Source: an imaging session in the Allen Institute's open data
# Serotonin axons in motor cortex are most active while the tongue reaches for water

A thirsty mouse watches a water spout creep towards it. For several seconds it keeps mostly still. Then it starts licking at the spout, which is within reach but still dry. Finally the water comes and it drinks.

Serotonin neurons are best known for their activity in the first and last of these phases, waiting and reward. The serotonin axons seen here, in the motor cortex of one mouse, chose the middle one. They were quietest during the wait, switched on with the first dry lick, and mostly faded within a second or so of the water, while the tongue was still going. The cortical neurons around them divided the trial at the same boundaries. And the one neuron that had been given control of the spout fired hardest after the water arrived, too late to earn it.

## The circuit and the experiment

The dorsal raphe nucleus in the midbrain supplies the cortex with serotonin through thin, widely branching axons. Other work shows that most of its serotonin neurons fire steadily while a mouse waits for sugar and then burst on receiving it (Li and colleagues, 2016). Stimulating them makes mice wait longer for a reward, but does not make them press a lever for longer (Taira and colleagues, 2024). Recordings in the raphe do not tell us which of these messages reaches a particular piece of cortex.

In this eight-month-old male mouse, raphe serotonin axons carried a green calcium indicator and cortical neurons, presumably mostly excitatory ones, carried a red one. Both brighten with activity. They were imaged together for 30 minutes in a half-millimetre square of primary motor cortex, 172 µm deep, in layer 2/3. The field yielded 149 active neurons and 36 short stretches of axon, which may come from far fewer parent cells. Axonal calcium stands in for firing; serotonin release itself was not measured.

The task was a brain–computer interface. Each trial began with the spout withdrawing and a tone sounding. The brightness of one chosen cell, the conditioned neuron, then set the speed at which the spout approached. If the spout arrived within ten seconds, the next lick released water, and a new trial began once the neuron had dimmed. The mouse was rewarded on 148 of 158 trials. On 143 of these it began licking before the spout had arrived, typically 1.7 seconds ahead of the water. Each trial therefore had three phases: waiting, reaching with the tongue, and drinking.

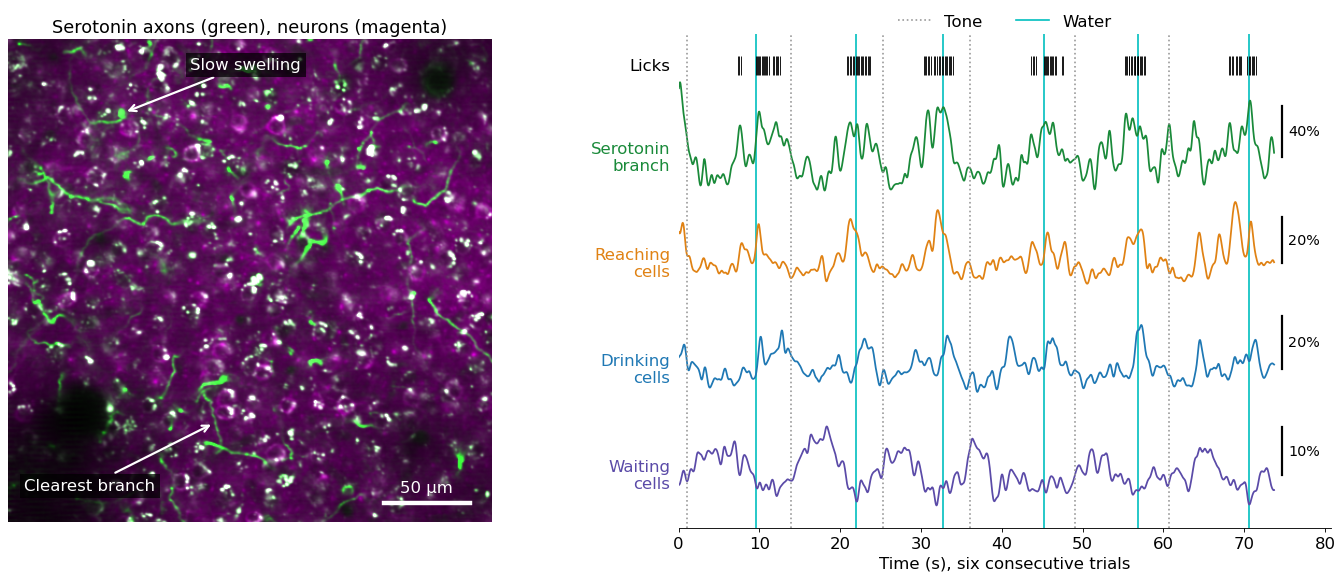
The left panel shows the centre of the field, with green axons winding among the neurons. The white specks are inert fluorescent granules, a useful gauge of what tissue movement alone can do to a signal. On the right, through six consecutive trials, one serotonin branch rises and falls alongside three groups of cortical neurons described below.

## Serotonin axons switch on with reaching and fade with drinking

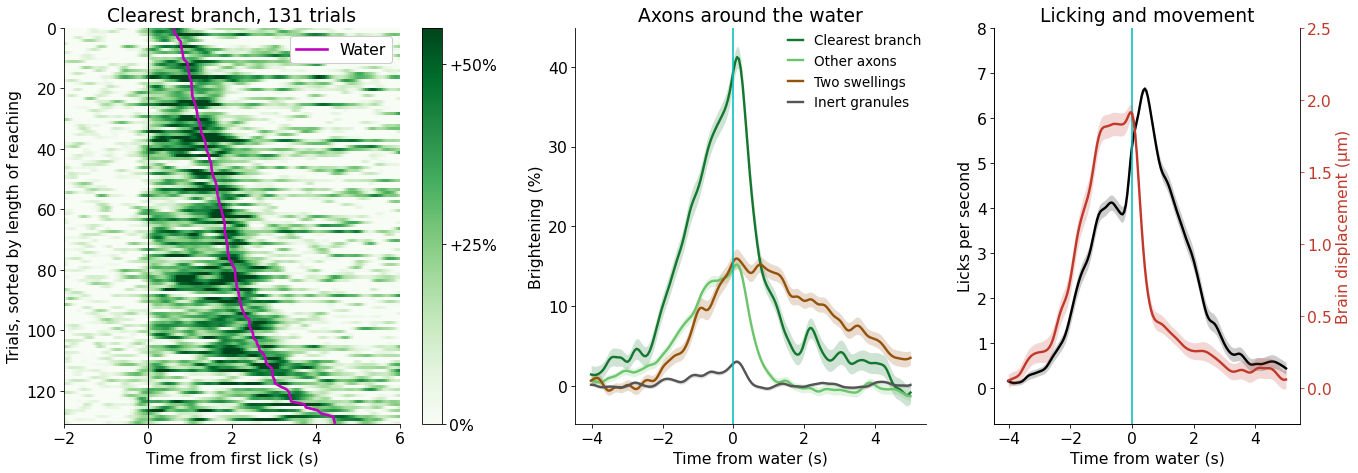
The axon branch with the clearest signal brightened by 29% during reaching, compared with the moments before. It brightened on 129 of the 131 trials in which reaching lasted long enough to measure. It was halfway up by the first tongue contact and stayed on for as long as the dry licking lasted, whether that was one second or four. Its response was the same size early and late in the session.

The response ended as drinking took over. The branch had lost half its signal 0.7 seconds after the drop, while licking was near its fastest. Between one and two seconds it stood only 6% above its waiting level, yet the mouse was still licking 3.9 times a second, against 3.6 during reaching. The branch therefore does not simply follow the rate of licking.

The response was shared across the field. All 33 other stretches, chosen by appearance alone, brightened during reaching, by 2 to 30% and on average by 12%. Their pooled signal halved about 0.6 seconds after the water and was gone soon after one second. Patches without a visible axon changed by only about 1%. Because each axon's light is mixed with that of surrounding tissue, differences in size between stretches mean little.

Reaching also displaces the brain, by nearly 2 µm, which could brighten a thin axon by moving it into focus. Movement does contribute: the inert granules brightened by 1.6% on average, and some by more than 10%. But the granules split almost evenly between brightening and dimming, which the axons did not. Twelve larger displacements in the opposite direction left the branch unchanged. Discounting changes of focus leaves 21% in the branch, 9% in the other axons and 0.5% in the granules. Discounting everything that varies with sideways movement too, which must also remove real movement-related activity, leaves 4 to 8%, 1 to 3% and nothing.

The likely source is a rise in the firing of raphe neurons, passed along their branches. Local control of calcium entry in the axons could also play a part.

## The axons follow vigorous action more closely than reward

The tone announces that water is on its way. Yet as it sounded, with the spout withdrawn and the mouse becoming still, the branch's signal fell by 7 percentage points (after subtracting a background artefact of nearly that size, which covered the field from tone to water). During the 78 waits longer than five seconds, the branch reached its low point within about two seconds and stayed below its session average until licking began. The other axons dipped as well. These fibres showed no sign of the raised activity during waiting that is reported in the raphe.

Nor did the branch need water. On the nine missed trials in which the mouse licked, it brightened by 27% around the licks, about as much as on successful trials. A small extra peak just after the water coincided with the sharpest change of focus and appeared in the granules too, so it cannot be taken as a reward burst.

What the branch followed best was how far the brain was displaced, which is the only gauge of vigour here and also a source of artefact. Reaching licks displaced it strongly and drinking licks much less. The occasional forceful drinking lick came with a signal more than 20 points higher than the gentlest ones. The branch also brightened by 15% during 44 movements in which the tongue never touched the spout. It trailed the movement by about 0.15 seconds on the way up and 0.3 to 0.4 seconds on the way down, as a calcium signal should. The granules showed no such lag.

Two observations leave room for expectation. The branch crept up by about 4 points late in long waits, although only by about 2 in waits free of early movements. And for equal displacement, it was up to 15 points brighter during dry licks than during drinking licks, a gap that closed for the most forceful ones. Effort and imminent reward come together in this task, so they cannot be fully separated.

Serotonin axons in another frontal area also respond when mice start to run, and their activity follows pupil size better than running speed (Yogesh and Keller, 2025). A reasonable guess is that the raphe neurons serving motor cortex are driven by the exertion or arousal that accompanies an action. No pupil record was available here to tell those two apart.

## Two axonal swellings hold the signal for seconds

Not all of the axonal signal ended with the water. Two bright swellings, singled out by their activity, rose gradually through reaching and stayed high during drinking. They were 2 to 3 µm across and about 180 µm apart, one of them at the very edge of the field. One to two seconds after the water they were still 14% and 11% above their waiting level. They fell to half their peak about 3.1 seconds after the drop, against 0.7 seconds for the branch. Tissue movement accounted for little of this late signal.

Seen alone, the swellings would pass for reward responses, but they also rose during licking on missed trials. They may simply be slow copies of the reaching signal. A larger compartment has less membrane for its volume, so it should fill with calcium and clear it more slowly. In keeping with this, the swellings best matched a version of the branch's activity smeared over one to two seconds.

Against this reading, the fast branch also carried a bright spot of nearly the same width. The two swellings also fluctuated with each other (correlation 0.33) more than with the branch (0.11), and smearing did not fully explain their likeness. They could belong to a second raphe neuron that keeps firing during drinking. Either way, serotonin axons within one small patch of cortex carry calcium signals on two quite different time scales.

## Licking suppresses more cortical neurons than it excites

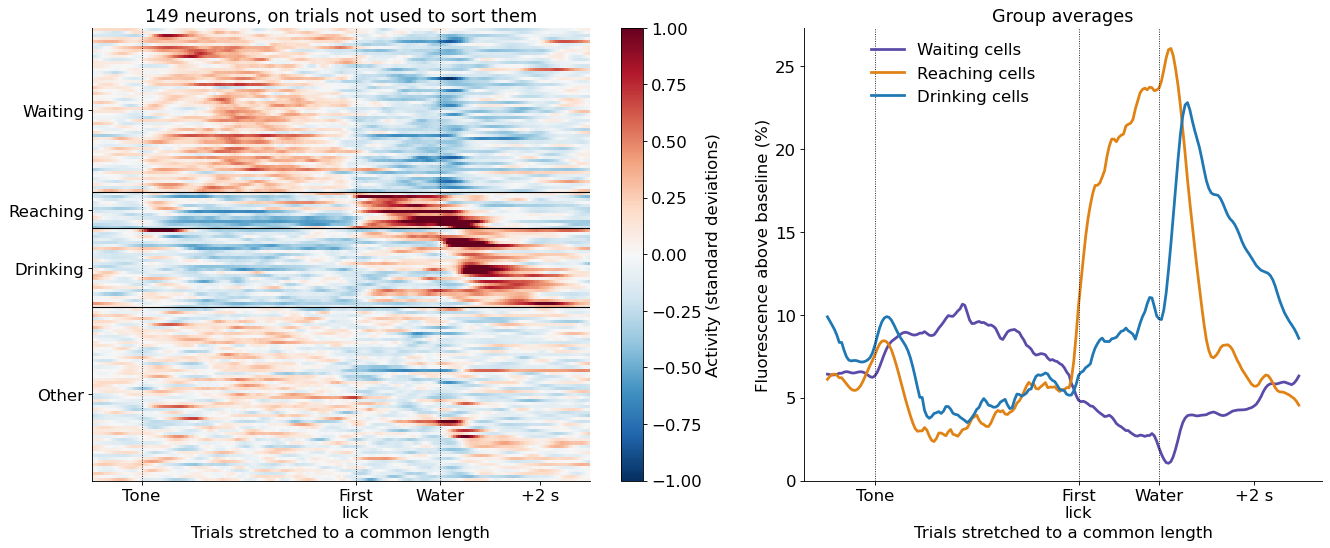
Three quarters of the active cortical neurons reliably preferred one phase of the trial (fewer in the figure, which sorts them on half the trials). The largest group, 68 cells or 46%, were waiting cells. They produced 3.9 calcium events a minute during the wait and only 1.0 a minute during reaching and drinking. (An event probably marks a burst of spikes, and these rates come from trials not used to classify the cells.) Their activity rose after the tone, peaked at about two seconds and sagged through long waits before licking cut it down. As a group, they did not build up towards the movement.

Fifteen neurons, or 10%, were reaching cells. They went from 1.9 events a minute during the wait to 11.8 during reaching, then dropped to 4.2 during drinking. Their signal halved 0.7 seconds after the water, just as the serotonin branch's did. Another 29 neurons, or 19%, were drinking cells, with 1.9, 3.7 and 10.2 events a minute across the three phases. The tone and the withdrawing spout clearly excited only 14 neurons within the first second.

Many weak decreases nearly cancelled a few strong increases. The average neuron produced 3.0, 2.7 and 3.2 events a minute in the three phases, so the circuit changed which cells were active while barely changing its total activity. The groups were intermingled, although reaching and drinking cells were commoner towards one side of the field. They were also stable: 92% of their members preferred the same phase early and late in the session.

The suppression did not come from the glow of neighbouring tissue. Movement exaggerates it, particularly the sharp notch just after the water, and gives even the granules an apparent preferred phase about half the time. But 56 of the 68 waiting cells remained reliably suppressed once focus was allowed for, and 40 under the harshest allowance for movement.

A plausible mechanism is that input related to licking drives a small set of excitatory cells together with local inhibitory interneurons, which then quieten the rest. The waiting cells might instead lose an input that is present only during stillness. Interneurons were not identified here.

## The serotonin branch moves with the reaching cells

From moment to moment, the serotonin branch rose with the reaching cells (correlation 0.66) and fell as the waiting cells rose (−0.51). Most of this reflects their common relation to behaviour. After allowing for the tone, licks, water and brain movement, correlations of 0.1 to 0.2 remained, with the same signs, where chance gave about ±0.05. The other axons, pooled, were coupled to both groups about as strongly.

It is tempting to conclude that serotonin silences the waiting cells, since many cortical pyramidal neurons carry inhibitory serotonin receptors. The timing gives that idea no particular support. Axon and neurons changed together, with neither leading at half-second resolution, and the waiting cells stayed suppressed during drinking, after the branch had faded. A simpler guess is that raphe and cortex both receive a signal about how hard the animal is trying. Even so, any serotonin released by these fast axons would arrive just when the reaching cells are most active and the waiting cells least.

## The conditioned neuron fires hardest after the water is earned

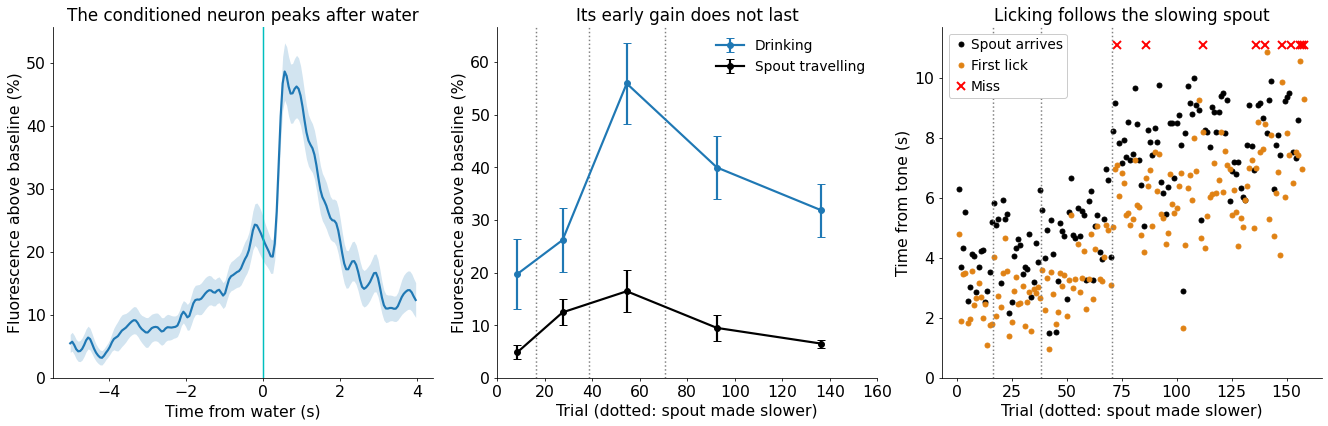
In this task, mice usually learn within minutes to raise the conditioned neuron's activity (Daie and colleagues, 2026, preprint). The 94% success rate suggests that this mouse did too, but the neuron itself shows at most a passing gain.

The conditioned neuron was a drinking cell, the fourth strongest in the field. It produced 4.7 events a minute during the wait, 10 during reaching and 24 in the two seconds after the water. Its main response began about 0.4 seconds after the drop and peaked near 50% above baseline. By then the spout had already arrived, and a large response only delayed the next trial.

The spout moved anyway, because the brightness needed to move it had been set below the cell's resting level. Resting fluorescence and noise, including any spikes too small to detect, supplied about 84% of the drive. On 60 of the 148 rewarded trials the spout completed its journey without any detectable event in the neuron. Events did help once the task became hard: after trial 70, the 78 successful journeys contained 54 of them and the ten misses only one.

There was a hint of early learning. The neuron's average signal while the spout travelled rose from 5% in the first 16 trials to 16% in trials 39 to 70, the largest rise of any cell. But the rise was statistically marginal, depended on a minority of trials and spanned a small shift of the imaged field. The response to drinking, which earned nothing, grew by a similar factor. By the last 44 trials the signal during travel was back at 6.5%. Brief learning and a passing rise in excitability would both fit.

Meanwhile the spout's speed for a given brightness was cut almost threefold, in three steps. The neuron did not keep up, and the journey lengthened from 3.9 to 8.2 seconds. The first lick moved from 3.0 seconds after the tone in the first 70 trials to 6.4 seconds afterwards, and in both periods it came when the spout had covered an estimated 70 to 75% of its path. A lick registers only when the spout is near enough to touch, but the first sizeable movement was postponed too, from 2.3 to 5.1 seconds. The mouse was apparently tracking the spout and reaching as it came within range.

A likely reason for the lack of lasting learning is that keeping still nearly always worked. When reward comes whether or not a cell fires, there is little to strengthen that cell's inputs during the wait.

## Part of the pattern is present without the task

Thirty-two of the neurons were also followed through two task-free periods of about five minutes each. Pairs that were active together in the task tended to be active together then too. Across 483 well-separated pairs, the pattern of co-activity matched the task pattern with correlations of 0.32 and 0.59, while shuffled cell identities never exceeded about 0.2.

Apart from fluctuations shared by the whole field, waiting and reaching cells remained weakly opposed, with average pairwise correlations of −0.03 and −0.05, against −0.08 in the task, although few reaching cells were in this sample. The conditioned neuron produced about 3 events a minute in one period and roughly three to four times as many in the other. Its rate in the task lay in between.

The task thus seems to draw on groupings that exist without it. These could reflect local wiring, or shared input during spontaneous mouth and body movements, which were not monitored in these periods. Tissue movement could also contribute to the match.

## What this session suggests

In this mouse, a small set of motor cortex neurons and the serotonin axons running among them marked the same brief episode, the vigorous reach just before reward. Nearly half of the active neurons were suppressed at that moment, and another set took over once the water came. Because the conditioned neuron made no lasting gain, the session shows what these axons do in a nearly automatic reward routine, and says little about their role in learning.

Whether they report effort or hope remains open. Delivering water unannounced to a spout already at the mouth, and asking for long reaches that are known to be fruitless, would separate the two.

